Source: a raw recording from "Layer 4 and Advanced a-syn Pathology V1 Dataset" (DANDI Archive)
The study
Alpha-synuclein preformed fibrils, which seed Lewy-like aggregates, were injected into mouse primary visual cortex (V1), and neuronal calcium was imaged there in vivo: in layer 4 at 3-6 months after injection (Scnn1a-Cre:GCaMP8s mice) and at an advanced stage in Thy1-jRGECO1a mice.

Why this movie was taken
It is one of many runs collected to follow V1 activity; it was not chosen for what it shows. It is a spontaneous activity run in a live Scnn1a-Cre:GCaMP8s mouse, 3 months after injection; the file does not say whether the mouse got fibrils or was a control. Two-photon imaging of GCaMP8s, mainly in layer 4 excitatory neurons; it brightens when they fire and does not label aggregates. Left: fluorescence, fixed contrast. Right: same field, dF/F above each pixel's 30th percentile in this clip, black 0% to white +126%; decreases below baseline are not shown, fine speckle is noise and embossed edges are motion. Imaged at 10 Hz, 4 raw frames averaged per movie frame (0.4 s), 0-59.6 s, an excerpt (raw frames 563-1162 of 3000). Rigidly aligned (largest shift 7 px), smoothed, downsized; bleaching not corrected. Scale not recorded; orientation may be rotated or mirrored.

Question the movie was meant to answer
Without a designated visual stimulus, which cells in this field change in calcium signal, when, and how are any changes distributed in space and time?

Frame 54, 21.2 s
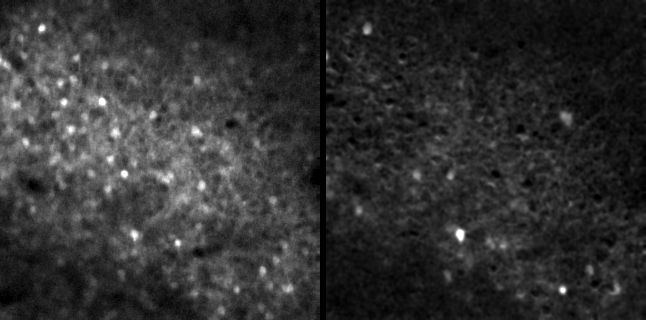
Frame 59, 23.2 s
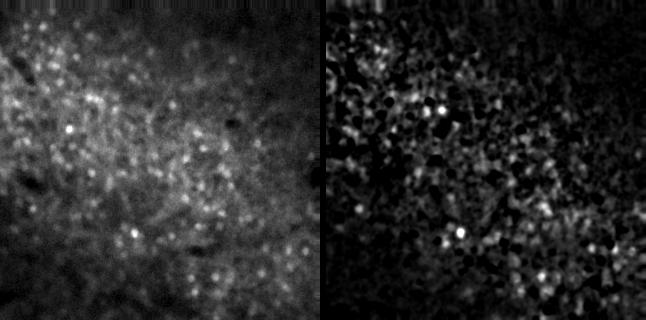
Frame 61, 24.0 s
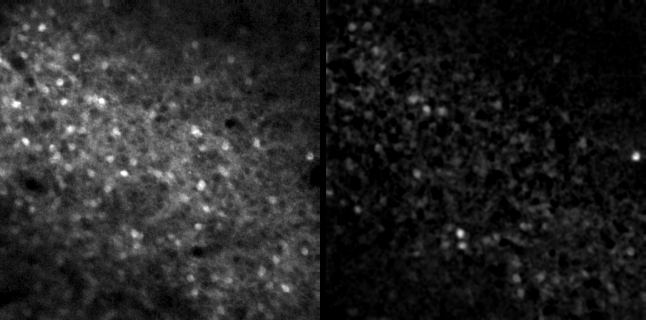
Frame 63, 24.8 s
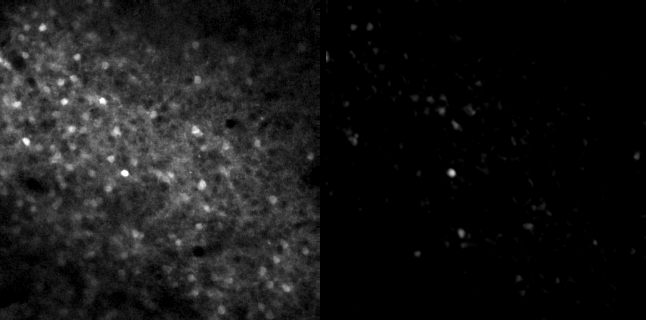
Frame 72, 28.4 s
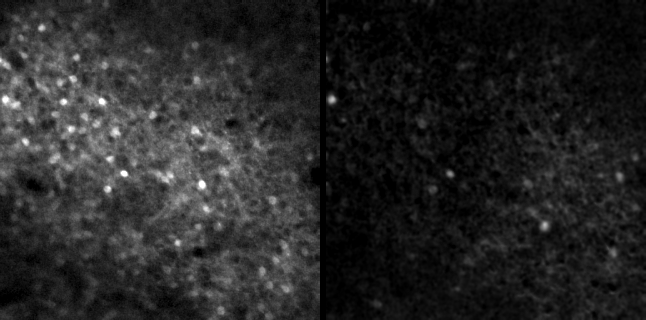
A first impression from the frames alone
Field brightening is repeatedly followed by field-wide dimming about 1.5-3 s later. Seen: haze or brightening near 21.2-23, 28.4, 33.2, 40.8 and 54.8 s is followed by lulls near 25.6, 30.0, 36.0, 43.2 and 56.8 s, while somata stay sharp. The notes treat these lulls as separate events. The dim frames include quiet somata and vessel interiors. Known: functional hyperaemia follows neural activity and arousal by seconds, and blood absorbs both excitation and emission light. Inference: the order suggests a delayed optical or vascular shadow after each arousal or movement event, perhaps superimposed on a real post-event drop in neuropil activity. The 15-30% size noted earlier is large for a purely vascular effect, which leaves mechanical changes in the optical path, laser power or true suppression open. The sequence is less clear after 48.0 s.

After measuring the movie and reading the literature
Brain haze dims while cell bodies mostly stay
In one minute of resting mouse visual cortex the background glow between nerve cells sank by about 15-30% five times, much more than the cell bodies did, so it was not just a shadow over the whole picture, and the claim that each dip follows a brightening is weak.

What cannot be tested comes first. There is no behaviour, laser log or calcium-insensitive channel, and only 600 of 3000 raw frames, so the cause of the dimming is untested. The claim that dimming follows brightening did not hold up well: 3 of 8 clear peaks are followed by a deep dip within 0.8-3.6 s, and 3 of 5 deep dips are preceded by one, against 41% of random times.

The dimming itself is real. Mean brightness falls from about 278 to 231 at 9.2 s, 212 at 25.6 s, 192 at 30.0 s, 212 at 36.0 s and 225 at 56.8 s. Dim images match the reference and no frame repeats. The 43.2 s lull is shallow, and the 28.4 and 33.2 s brightenings are mainly returns to baseline.

Is it a shadow or activity? Blood above the plane or a laser drop should scale cell bodies and their surroundings alike. I took quiet somata minus their neuropil ring, a difference that does not depend on detector offset. In 5 of 5 dips the rings fell more (x0.75-0.89) than the soma excess (x0.86-0.94); pooled, this held in 69 of 79 quiet cells. Uniform synthetic dimming gave 0.77 for both, background-only dimming 0.76 and 0.97. The real dips lie between, so a common loss or slight defocus is present: excess fell in 71 of 79 cells, and 1 px of blur alone gives 0.90. In-focus texture fell less than coarse background, so haze from other depths may outweigh layer 4 neuropil. Vessel interiors are clipped and cannot decide it; vessel size changed inconsistently.

In the 5 other movies the background also fell more than soma excess in 27 of 27 troughs, mostly small and chosen by background level. This is therefore ordinary across these mice, not special to this one. The bright-then-dim order passed p<0.05 in 5, 5 and 3 of 6 settings in three clips of mouse 1155, and in 0 of 6 in each clip of three other mice, with the grating run reversed. Settings were not corrected for, and one early statistic gave p=0.11.

Background rises with soma activity at zero lag (r=0.50), but fewer active cells in dips is a small, confounded effect.

Coherent V1 neuropil weakly shared by somata is known (PMC5519560), as is haemodynamic occlusion, about 1% on average for GFP at locomotion onset (PMC12119086). What remains new is a layer 4 example. The delayed shadow is disfavoured as the sole cause and kept as a contributor. The record does not mention it, and nothing here bears on synuclein, since the injection group is unknown.

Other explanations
1. Pure haemodynamic shadow, the first reader's lead: 10% as sole cause, about 50% as contributor. For: smooth field-wide maps with gradients, timing of about 2 s where a peak exists, some vessels about 8-14% larger at 25 s. Against: it should scale soma excess and ring alike; vessels unchanged at 36 s; average GFP effect at locomotion onset about 1%.
2. Laser power or detector gain: 5% as sole cause. Against: same test, and unequal dips across the field.
3. Axial motion or defocus: 15%. For: a plane shift at 23.2 s precedes the 25 s dip, and 1 px blur alone lowers soma excess to 0.90, so it could account for the soma loss. Against: blur leaves the ring at 1.01, and dim images match the reference. A mechanical change that removes only superficial haze is not excluded.
4. For the sequence only: slow fluctuation with no special order, about 55%. For: 3 of 8 peaks followed, 3 of 5 dips preceded against 41% chance, six settings x six movies tried. Against: surrogate tests favour an order in all 3 movies of mouse 1155.
5. Active-soma compensation hiding an optical loss: 5%. Quiet and active halves give nearly the same excess.

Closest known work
Nearest for the favoured reading: PMC5519560 (opened by passages). Same: V1 neuropil is highly coherent over at least 200 um, state-dependent, and weakly shared by somata; vessel lumens show neuropil contamination (scale about 0.6). Differs: L2/3, correlations under gratings, no post-event dip. What is left as new: only a layer 4 GCaMP8s example of 15-30% spontaneous dips in one clip.
Nearest for the first reader's reading: PMC12119086 (opened). Same: plane-wide brightness changes attributed to vessels above the plane; a delayed transient dip in L5 in closed-loop locomotion. Differs: GFP, about 1% on average, common factor.
PMC11209646 and PMC5883328 (abstracts only, a check, not opened): arousal-linked global voltage and blood signals, wide-field or multi-area.
PMC8643497 (abstract only, a check, not opened): cortical dysfunction after fibril seeding; this mouse's group is unknown, so no comparison.

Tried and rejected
- Pixel regression on the field suggested one multiplicative factor (slopes 0.74-0.82, fixed point mostly near 240), which went against my reading. Set aside because it cannot separate local background from soma-specific signal.
- Vessel area: noisy, clipped, inconsistent.
- Frame-edge padding to recover removed shifts: usable at only a few frames near 21-24 s.
- Uncorrected active-cell counts of 5.7 against 19.0 shrank to 12.6 against 16.3 mid-level and 21.8 high; without the motion epoch high is only 15.4.
- First asymmetry statistic: main p=0.11, rec_16238942 0.046, rec_16238955 0.010, others 0.34-0.40; main in a check p<0.0025-0.10. Not corrected for the many settings.
- Dark level of 170 instead of 240: ring 0.80-0.89, excess 0.86-0.95; the gap narrows but stays.
- Autocorrelation shows no strong undershoot (-0.07 at 2.8 s).
Could processing have made it? Clipping and 8-bit gamma were passed through the controls. Averaging 4 frames and resizing are linear and cannot dim the field; averaging during motion can blur cells, not the ring. The clip is 600 of 3000 raw frames, so the order and number of events may not hold for the run. The left panel uses one fixed contrast; the black right panel in dips is a display of values below baseline.

